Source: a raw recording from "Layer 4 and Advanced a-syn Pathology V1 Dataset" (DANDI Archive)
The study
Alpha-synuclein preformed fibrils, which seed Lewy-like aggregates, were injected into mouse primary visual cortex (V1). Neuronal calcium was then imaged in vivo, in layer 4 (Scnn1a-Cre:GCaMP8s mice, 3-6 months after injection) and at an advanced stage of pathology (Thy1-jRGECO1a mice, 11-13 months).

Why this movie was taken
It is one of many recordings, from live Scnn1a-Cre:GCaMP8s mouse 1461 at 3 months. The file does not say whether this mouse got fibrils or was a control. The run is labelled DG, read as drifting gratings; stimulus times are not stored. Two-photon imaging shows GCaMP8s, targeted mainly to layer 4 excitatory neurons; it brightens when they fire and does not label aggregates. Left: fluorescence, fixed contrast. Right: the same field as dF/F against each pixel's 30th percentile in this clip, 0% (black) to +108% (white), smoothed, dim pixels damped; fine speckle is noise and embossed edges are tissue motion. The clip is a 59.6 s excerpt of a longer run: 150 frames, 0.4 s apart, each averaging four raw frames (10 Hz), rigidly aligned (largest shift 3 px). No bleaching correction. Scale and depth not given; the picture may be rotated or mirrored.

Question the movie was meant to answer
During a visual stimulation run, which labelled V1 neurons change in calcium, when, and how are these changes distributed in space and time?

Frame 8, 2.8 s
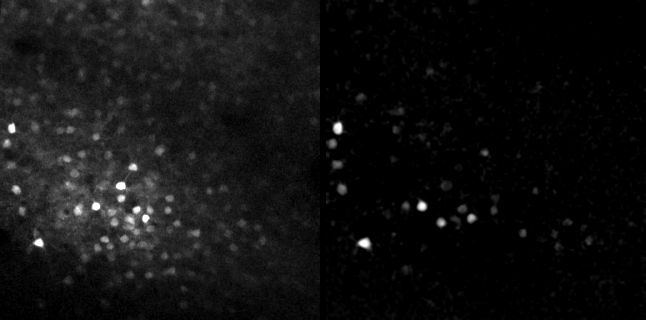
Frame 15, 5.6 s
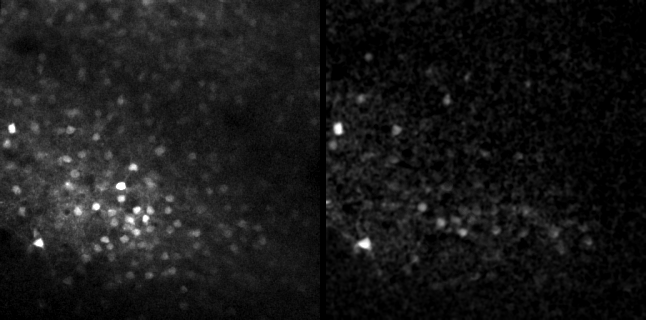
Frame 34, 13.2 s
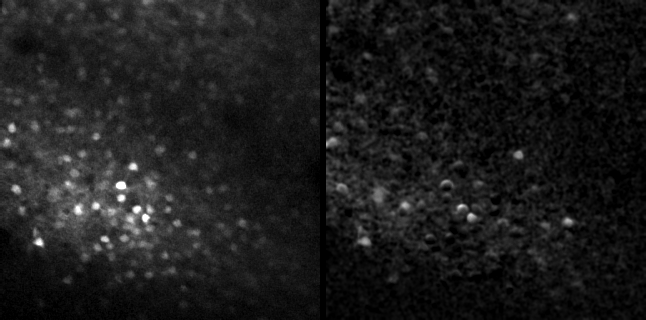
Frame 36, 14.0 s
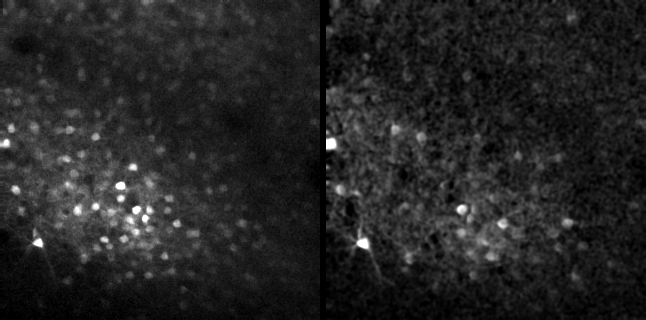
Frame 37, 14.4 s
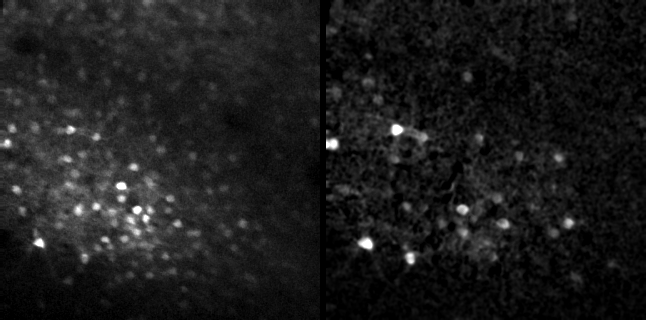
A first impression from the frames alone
Neurites of one neuron light only near bout onset, not whenever the soma is bright. Frames: processes are bright with the soma at about 1.2-2.0, 9.2-10.0, 14.0 and 34.0 s, and what looks like the same outward branch recurs at 14.0 and 34.0 s, even in the fluorescence panel. At 2.8-3.2 s and 14.4 s the soma is still at the scale top but the long branch is faint or absent. The process-bright moments coincide with strong or weak diffuse rises. Established: thin dendrites clear calcium fast, back-propagation can weaken within a train, and synaptic drive can boost dendritic calcium. Inference: the branch signal may report spikes coinciding with network input rather than spike rate alone. Clipping of the soma hides rate changes, so a larger initial burst is the simplest rival.

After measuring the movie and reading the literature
Neuron's thin branch brightens only as soma rises
In one mouse visual-cortex neuron, a thin branch brightened in all five bouts as the cell body's calcium rose and faded sooner than the cell body, which fits ordinary faster calcium clearing in thin processes; a small extra effect of surrounding activity cannot be excluded.

First, what could not be tested: no spikes, voltage or axial position were recorded, frames are 0.4 s, and the result rests on one neuron and five bouts. The faster fading was not clearly repeated in any of five other movies.

The observation is real. A neuron at the lower-left margin has a thin outward process that stands out while its cell body is brightening and fades while the cell body still looks white. It brightens in 5 of 5 bouts, to 16-21 units from a median of 7.8; neighbouring lines vary by 1.2-1.8. The first reader listed four of these bouts.

The eye was misled by the display. Up to 73% of the soma's core pixels are clipped. Rebuilt from unclipped pixels, the soma jumps in every bout and declines slowly. From 34.0 s it falls 1, .69, .59, .46 while the process falls 1, .20 and then to baseline.

The soma's level explains 43% of the process signal; its increment, with a short memory, explains 77% with parameters chosen on training data, near the noise ceiling of 78%. A simulated process with the soma's own kinetics would be explained by level just as well (78%), so the failure of level is what shows the faster decay. With each bout left out, all five peaks are predicted above threshold. None of 119 other cells predicts the process as well. Weak and strong drive share one slope, so the process is not reserved for bout onsets.

The proposal that the process reports spikes coinciding with network input is not supported, though not closed. Field brightness adds about 1.5 points of variance, just above the shifted-trace limit for the far field and just below it for the local field. With a bright field and little somatic drive the process averaged 7.9. Against my reading, the four bouts with brighter fields were under-predicted by 1.4-3.0 units and the fifth was over-predicted by 4.7. Residual clipping or indicator saturation, stronger when the soma starts high, would do the same. Frames 126-127 are also brighter than predicted, and never-clipped pixels alone give 68%. Two other processes of the cell gain less.

In another mouse, three processes of one neuron follow the soma, but the faster rule helps clearly in only one. Motion is a poor account.

Slower somatic than dendritic transients are stated for V1 layer 5 in PMC6974354, and PMC6821494 builds branch-specific decay into its correction. Fast clearance in a thin process is therefore the ordinary explanation, by inference. Fibril status is unknown, so nothing bears on pathology.

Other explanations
1. Network or synaptic input adds to branch signal beyond somatic drive (about 12% as a material part). FOR: the held-out bout errors above; branch against field brightness r 0.54, 0.42 with dim pixels away from the cell; residual r 0.19, and 0.41 in only 10 high-drive frames. AGAINST: field brightness raises nested R2 only from .770 to .786 (far; shifted 95th percentile .781) or .785 (local; .786), so far just exceeds and local does not. With bright field and little drive (13 frames) the branch averages 7.9, v 6.6 in 65 frames low in both.
2. Weakening of back-propagation within a train (about 5%; not separable at 0.4 s). FOR: branch falls within a bout. AGAINST: the second rise at frames 15-16 relights it, a little more than the held-out prediction.
3. Axial or lateral motion (under 3%). FOR: soma distorted at frame 146; neighbouring dim cells brighter at frame 4. AGAINST: residual shifts at most 0.15 px; branch against template similarity r 0.08. True axial position was not recorded.
4. Processing or display. Clipping did create the impression of a steadily bright soma. It did not create the branch, which is far below the ceiling in the fluorescence panel. Four-frame averaging cannot make a fast branch from a slow soma but blurs order within 0.4 s. The excerpt limits the count to 5 bouts. The dF/F percentile was not used in the traces. Soma blur is unlikely: flank-subtracted, and the distal half follows too (R2 0.65).
5. Axon rather than dendrite: cannot be told.

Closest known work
Nearest: PMC6974354 (opened by passages), V1 layer 5, awake, GCaMP6s. Same: soma and dendrite transients highly correlated, and rise and decay stated to be slower in soma than in dendrites. It also reports about 40% of somatic events failing to reach the tuft. Differs: apical tuft, many cells.
PMC6821494 (opened by passages), motor cortex. Same: notes different decay of back-propagation transients in soma and dendrite; its correction deconvolves the soma and fits each branch its own amplitude and decay. Most dendritic transients coincide with global events. Differs: finer resolution and some residual local activity.
PMC6664352 (opened by passages): review, background on indicator kinetics.
PMC8643497 (opened by passages): fibril-seeded mice, somatic activity; no dendrite-soma kinetics in the passages seen.
PMC9795003 and PMC8979587: openings only, not opened; faster dendritic calcium in culture, and branch-specific spike-evoked calcium.
Left as new: only that one cell in a layer-4-targeted line shows it; no new principle.

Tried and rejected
Soma level alone (0.43). Adding soma level or a squared drive term (0.80, no gain over 0.81). Field brightness alone (0.22). My first field-brightness region included the cell, so a check repeated it with regions avoiding it. Motion. My first report counted the second neuron as a partial repeat; comparing level with drive does not support that for decay. My first report also used the high drive R2 as evidence; a same-kinetics simulation gives an equally high value, so only the gap over soma level counts.

